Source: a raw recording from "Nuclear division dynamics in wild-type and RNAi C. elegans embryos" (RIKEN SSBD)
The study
A collection of 3D time-lapse DIC recordings of early C. elegans embryos, either wild type (N2) or with one gene silenced by RNAi, made to measure nuclear division dynamics.

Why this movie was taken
It is one recording of many, not chosen for what it shows, and may be uneventful. The embryo was treated with RNAi against pat-4 (C29F9.7), which encodes an integrin-linked kinase homologue; how well the gene was silenced here is not stated. Imaging is label-free DIC, so there is no marker or colour; contrast comes from refractive differences. The six panels are six focal planes of the same embryo, 3.5 µm apart, in reading order, so a nucleus can pass from one panel to the next. Scale 0.158 µm per pixel; anterior is not marked. There are 174 frames, 40 s apart, from 0 to 115.3 min; time zero is the start of recording, and time since fertilisation is not recorded. Each frame was shrunk and divided by its median brightness, so overall brightness changes cannot be read. In this copy 96 frames are missing and black, so events may fall in gaps. Another pat-4 recording and wild-type recordings are in the same collection for comparison.

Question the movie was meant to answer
When and where do nuclei divide in an early embryo treated with pat-4 RNAi, and does this differ from wild type?

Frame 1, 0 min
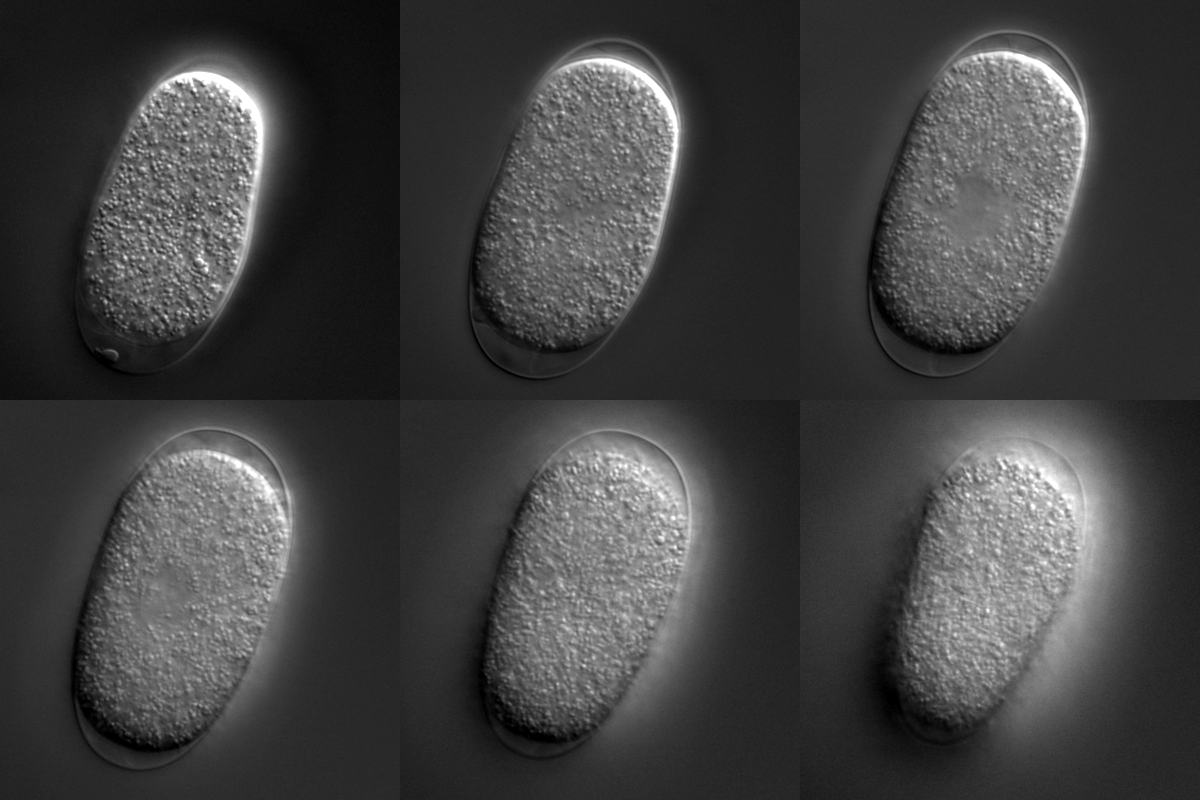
This is a one-cell *C. elegans* embryo inside its eggshell, a single large cell packed with yolk and lipid granules. Nuclei and spindles exclude these granules, so in DIC they appear as smooth areas. Normally the egg and sperm pronuclei meet, move to the centre with their centrosomes and rotate onto the long axis. Cortical PAR polarity then makes the force generators pull harder on the posterior aster, so the spindle shifts and the cell splits into a larger AB and a smaller P1, which divide out of step. The recording tests whether pat-4 RNAi alters this timing or placement. PAT-4, an integrin-linked kinase homologue, is known mainly for muscle attachment later in embryogenesis, so early divisions may well look normal.

The zygote is undivided, with no furrow in any plane. A single granule-poor area lies near mid-cell in the two middle planes, without the crisp round outlines of intact pronuclei. The zygote has therefore probably passed pronuclear meeting and is near nuclear envelope breakdown or assembling its spindle, although a nucleus slightly out of focus could look similar. A small body in the space at one end of the shell is probably a polar body, which would tentatively mark that end as anterior.

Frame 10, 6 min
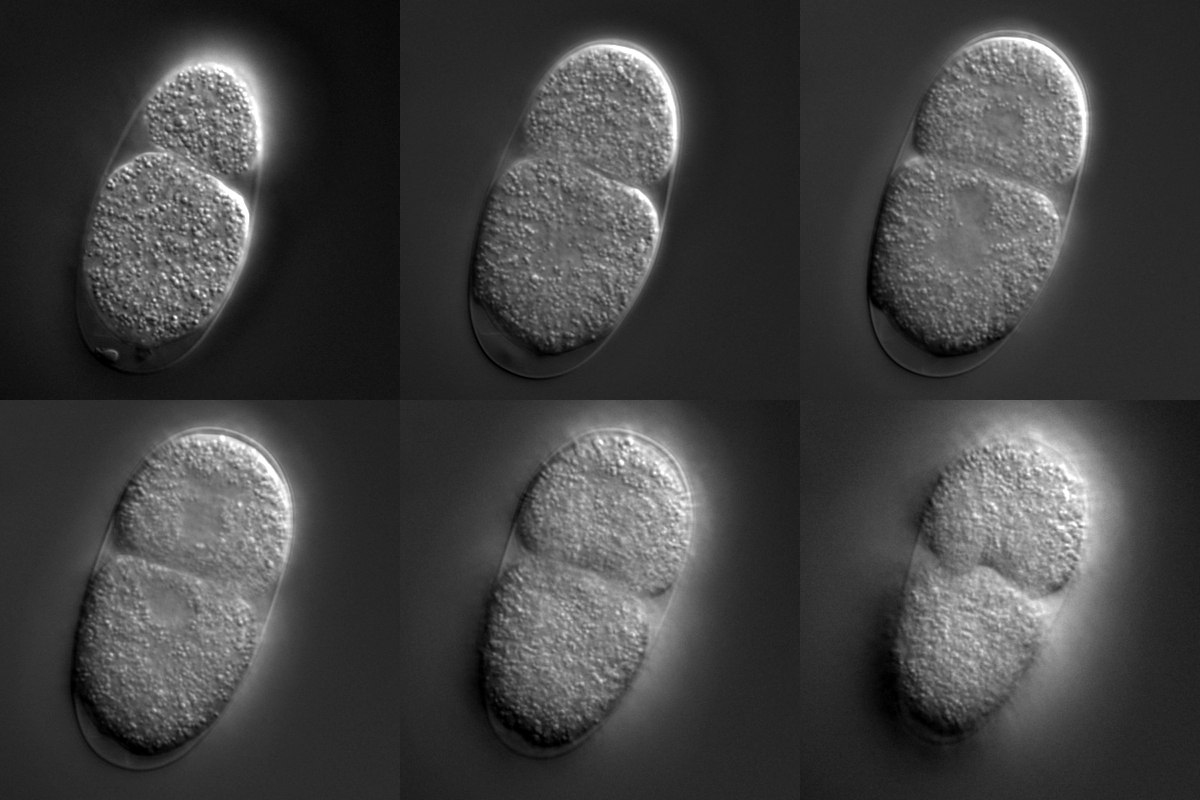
The zygote has completed its first asymmetric division, making a larger AB and a smaller P1. AB lies at the polar-body end, which strengthens that end's identification as anterior. By 1–2 min the granule-poor area had lengthened along the long axis and reached toward the posterior, crossing the two middle planes at a tilt. This fits a spindle aligning and then elongating as cortical dynein pulls on its asters, and supports the earlier reading of a zygote entering mitosis. Chromosome separation itself is not resolved, and furrowing fell in the unrecorded gap before 6 min.

A boundary now separates the cells in every plane, and P1 has moved up against the posterior end of the shell. AB has a round smooth area near the new boundary, probably its re-forming nucleus, with a more irregular clear zone anterior to it that is probably the aster. P1's clear areas are less easily assigned. Spindle orientation and unequal cleavage look normal so far.

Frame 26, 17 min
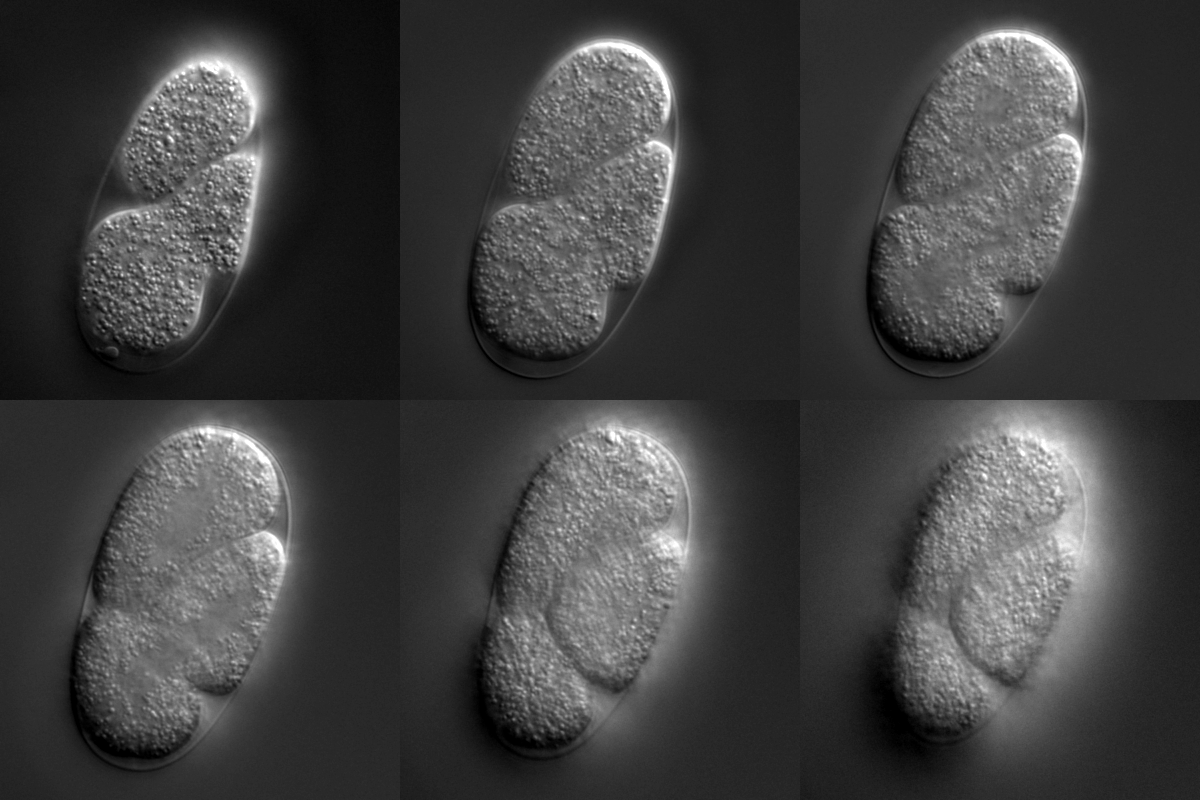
AB is now dividing while P1 has only just entered mitosis, so the normal lead of AB over P1 is intact. By 8 min both cells had re-formed round interphase nuclei, which settles P1's unclear areas. At 15 min AB had lost its nuclear outline and held a broad clear zone across the long axis, fitting a transverse spindle, while P1 still had a large intact nucleus.

Within two minutes, AB's furrow has cut in from its anterior side; the two halves look separate in the deepest planes but stay joined in the others. One half is shifting posteriorly alongside P1, probably because the elongating spindle skews in the tight shell. That makes it the presumptive ABp, and its side the future dorsal side.

P1's nucleus has given way to a clear zone elongated near the long axis, indicating nuclear envelope breakdown and an axial spindle, probably after dynein-driven centrosome rotation. Timing and geometry still look wild type.

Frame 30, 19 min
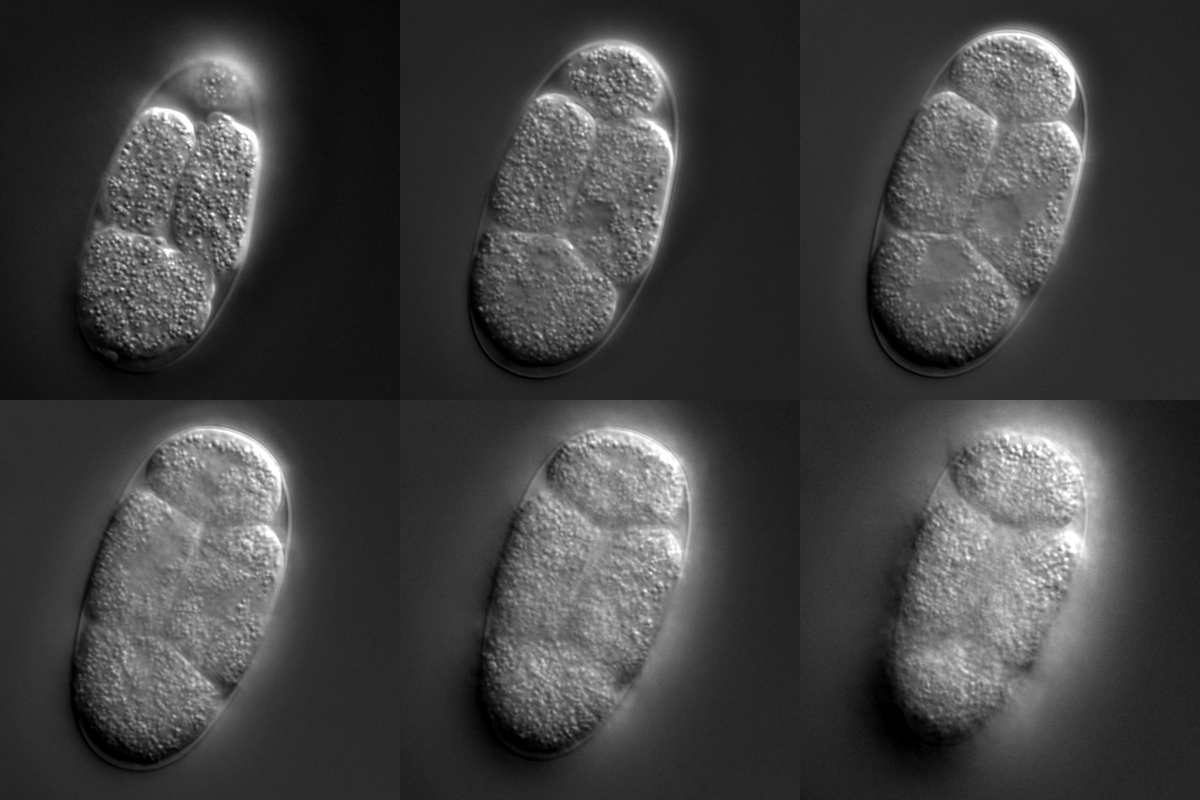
The embryo has reached the four-cell stage, with P1 cleaving only about a minute or two after AB, so the short AB-to-P1 delay is preserved. AB's remaining furrow closed first, separating ABa from ABp in all planes. P1's furrow followed quickly: at 18 min it notched the dorsal side in the shallowest plane while the deepest plane already showed a boundary, and by 19 min P2 was separated from EMS throughout.

The packing is the normal diamond: ABa anterior, P2 posterior, ABp dorsal and EMS ventral, which supports the earlier ABp assignment. P2 touches ABp and EMS but not ABa. In wild type, those contacts let P2 signal through Notch to ABp and through Wnt to EMS; the signalling itself is invisible here.

ABa and ABp have smooth areas near their shared boundary, probably re-forming nuclei. Those in EMS and P2 are more diffuse, consistent with their later mitotic exit. Nothing here yet suggests a pat-4 effect.

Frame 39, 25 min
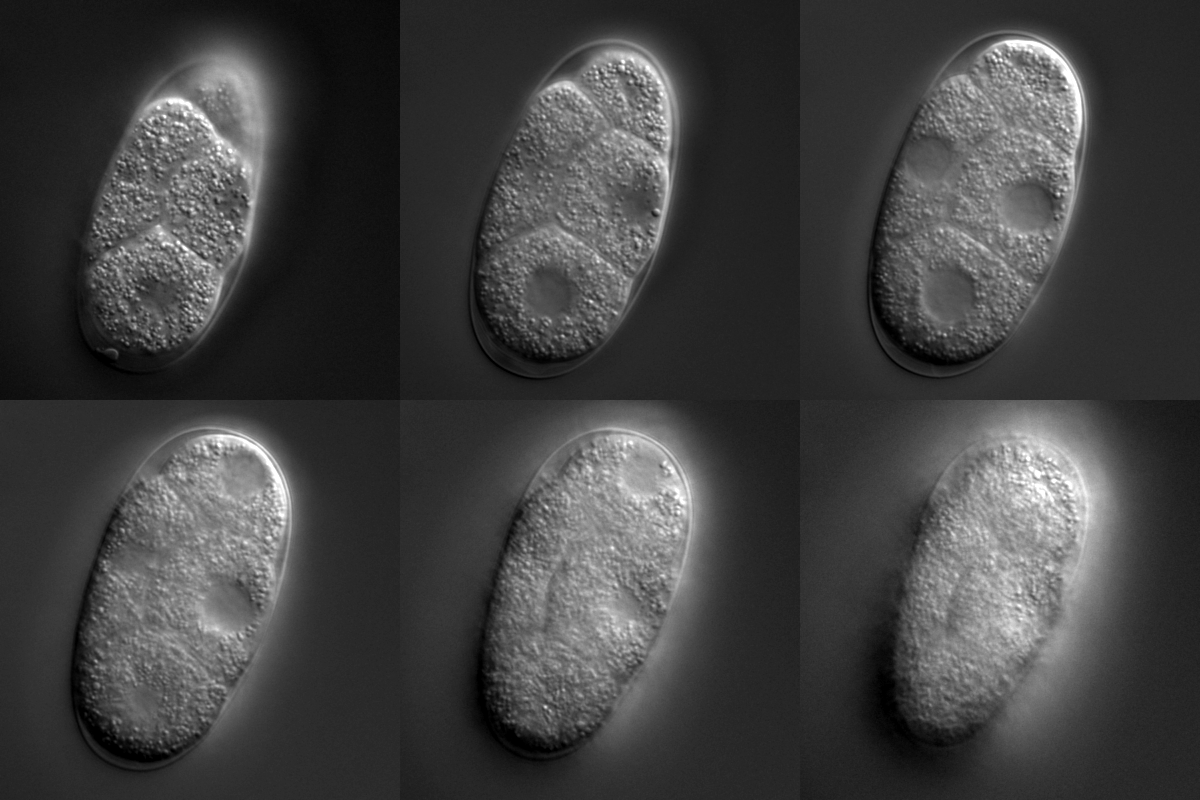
All four cells are in interphase, and no cell has divided since 19 min. The diffuse clear zones at mitotic exit have become round, granule-free nuclei in every cell by 23 min, showing that ABa, ABp, EMS and P2 all completed mitotic exit and are importing proteins and swelling. By 25 min the ABa and ABp nuclei look larger than those of EMS and P2, as expected if the AB daughters keep their lead. ABa's nucleus has moved from the cell boundary toward its cell's centre, whereas ABp's now lies near the outer dorsal surface.

The cells have also repacked, mostly between 23 and 25 min. EMS extends posteriorly beside P2, P2 sits more dorsally against ABp, and the clefts between them have closed. Cortical relaxation after cytokinesis, with cadherin-based adhesion, probably lets contacts spread. P2 still touches ABp and EMS, so its signalling contacts remain. Nothing here departs clearly from wild type.

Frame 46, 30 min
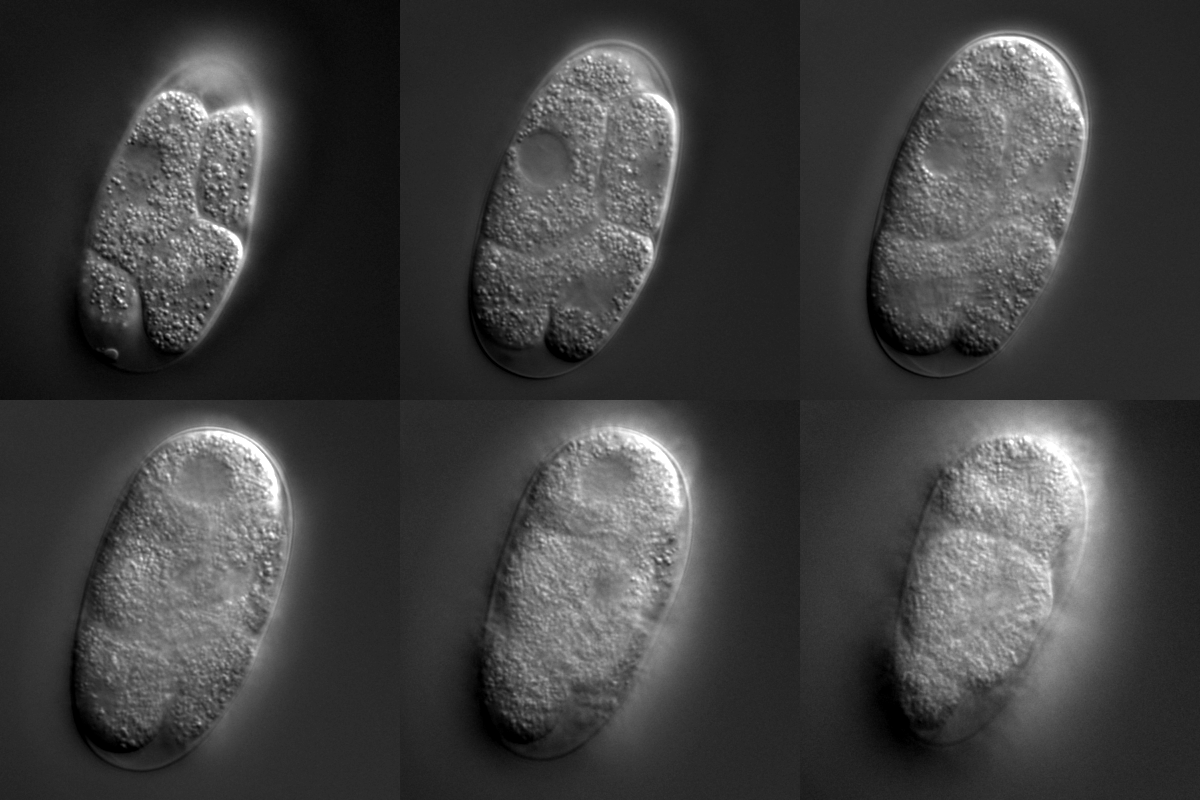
The two AB daughters have entered mitosis and are cleaving near-synchronously, while EMS and P2 still hold large intact interphase nuclei, so the AB lineage keeps its lead. ABa's furrow has cut in from the anterior end. Its halves are separate in the shallowest plane but appear joined in the middle planes, where a granule-poor band, probably the late spindle, remains. ABp has lost its interphase nucleus. One presumptive daughter lies posteriorly in the shallow planes and the other apparently deeper and more anteriorly, so its spindle probably lay largely across the imaging planes. Completion of its cleavage is not resolved.

ABa's furrow is also tilted. In wild type, actomyosin-driven chiral cortical flow skews these spindles and sets left-right handedness. The skew here is compatible with that, but the missing minutes hide its onset, and the stack's orientation is unverified. Rounding during mitosis has reopened clefts between cells. Division order still looks wild type.

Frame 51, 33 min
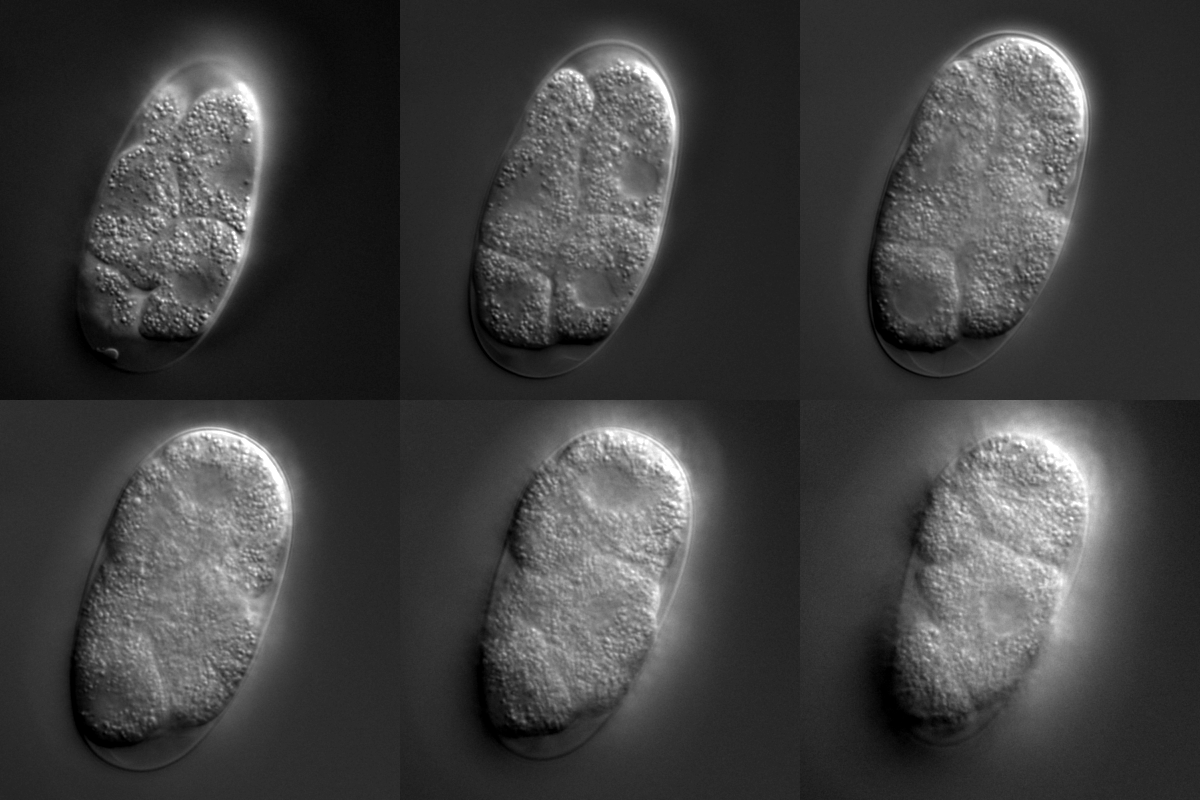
The embryo has reached the six-cell stage. Both AB-daughter divisions are complete, and EMS has now entered mitosis while P2 lags. The ABa daughters are separated by a full boundary and have re-formed round nuclei. ABp's daughters show nuclei too, one shallow and posterior, the other in the deepest plane and farther anterior. This confirms ABp's cleavage, left unresolved at 30 min, and its spindle tilt through depth. If shallow planes face the viewer unmirrored, the deep daughters lie on the left, and the more anterior deep ABp daughter fits wild-type chirality.

EMS has lost its crisp nucleus, leaving a diffuse clear zone stretched roughly along the long axis. Its envelope has probably broken down as a spindle forms; in wild type, Wnt signalling from P2 helps align that spindle. A ventral notch appears in the shallowest plane within the last 40 s. This could be early furrowing, or just the cell being squeezed by neighbours. P2 still has a nuclear clear area, so the expected AB–EMS–P2 order holds.

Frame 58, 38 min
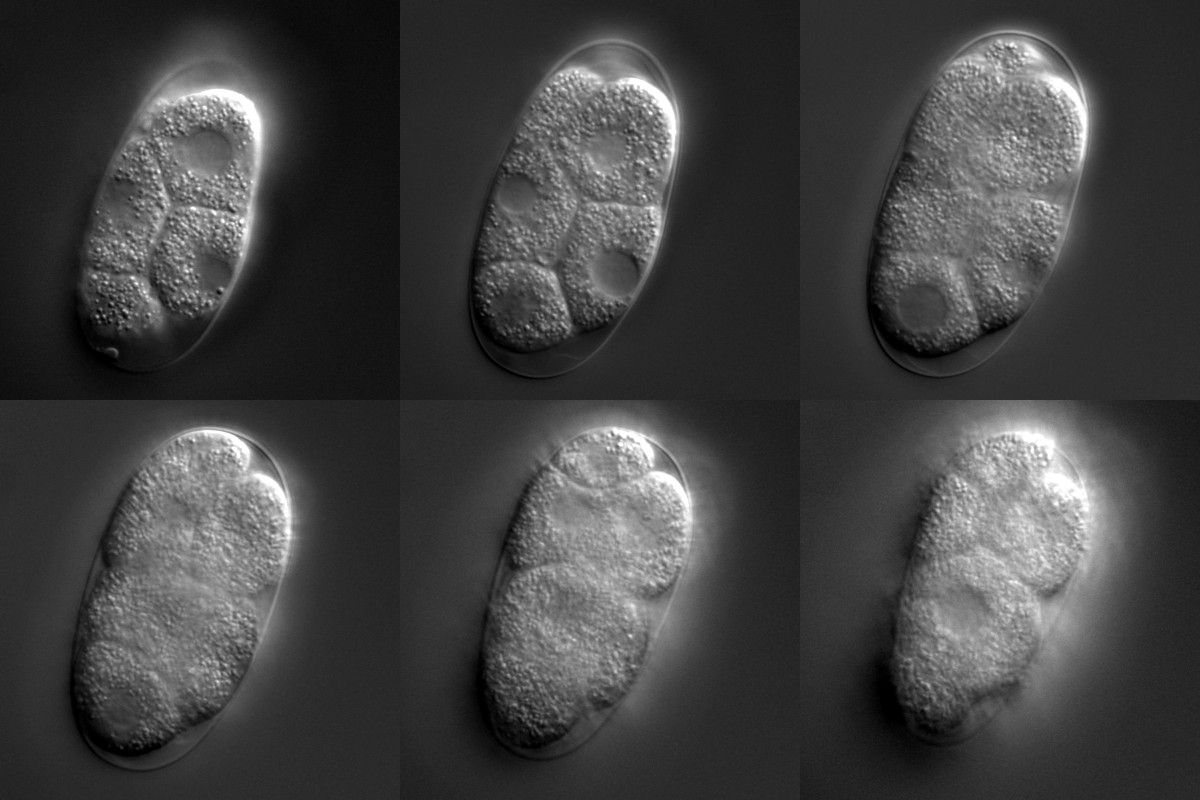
EMS has divided into an anterior MS and a posterior E, and P2 has followed into mitosis, so the AB–EMS–P2 order is preserved. The ventral notch seen at 33 min was the start of EMS's furrow: it deepens at 34 min in the shallow planes, and by 35 min MS has a rounded new edge against E. Its position fits cleavage along the long axis. MS shows a crisp, round nucleus by 38 min; E's is harder to assign.

P2 had lost its clear nuclear outline by 35 min. A small, curved-edged cell now caps the posterior end, cleft from a larger dorsal cell. These are probably P3 and C, the products of P2's unequal cleavage, although the division itself fell in the gap and completion is not certain in every plane. If so, this is the eight-cell stage.

The four AB granddaughters remain in interphase with large nuclei. The shallow ABp daughter has spread posteriorly, into space E has vacated. No pat-4 effect is evident.

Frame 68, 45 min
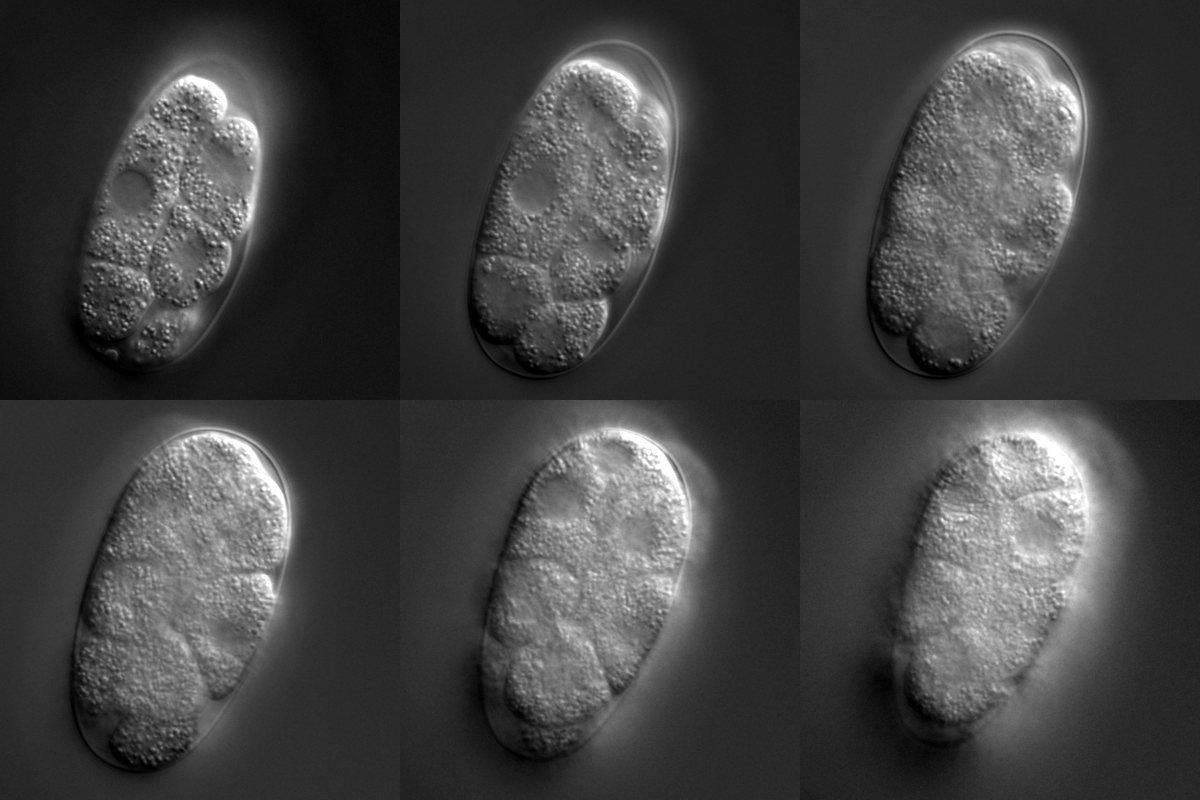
All four AB granddaughters have divided together while MS, E, C and P3 stayed in interphase, so AB cells keep their faster cycle. At 41 min each of the four still held a large nucleus; by 45 min those nuclei are gone and each territory holds two smaller cells, so the round took less than four minutes, although anaphase fell in the gap. At the anterior end ABal's region is split in two in the shallow planes, and ABpr's is split into lobes near the posterior end. ABpl's deep territory holds two rounded cells, and ABar's daughters lie at different depths. Clear zones in several are diffuse or elongated, as expected shortly after mitosis. That makes eight AB cells and about twelve cells in total.

MS's nucleus is crisp, round and larger than at 38 min, showing continued interphase growth. The deep posterior cells kept their places across the gap: E is ventral and C dorsal, both with crisp nuclei, and P3 caps the posterior tip. The lineage order looks wild type.

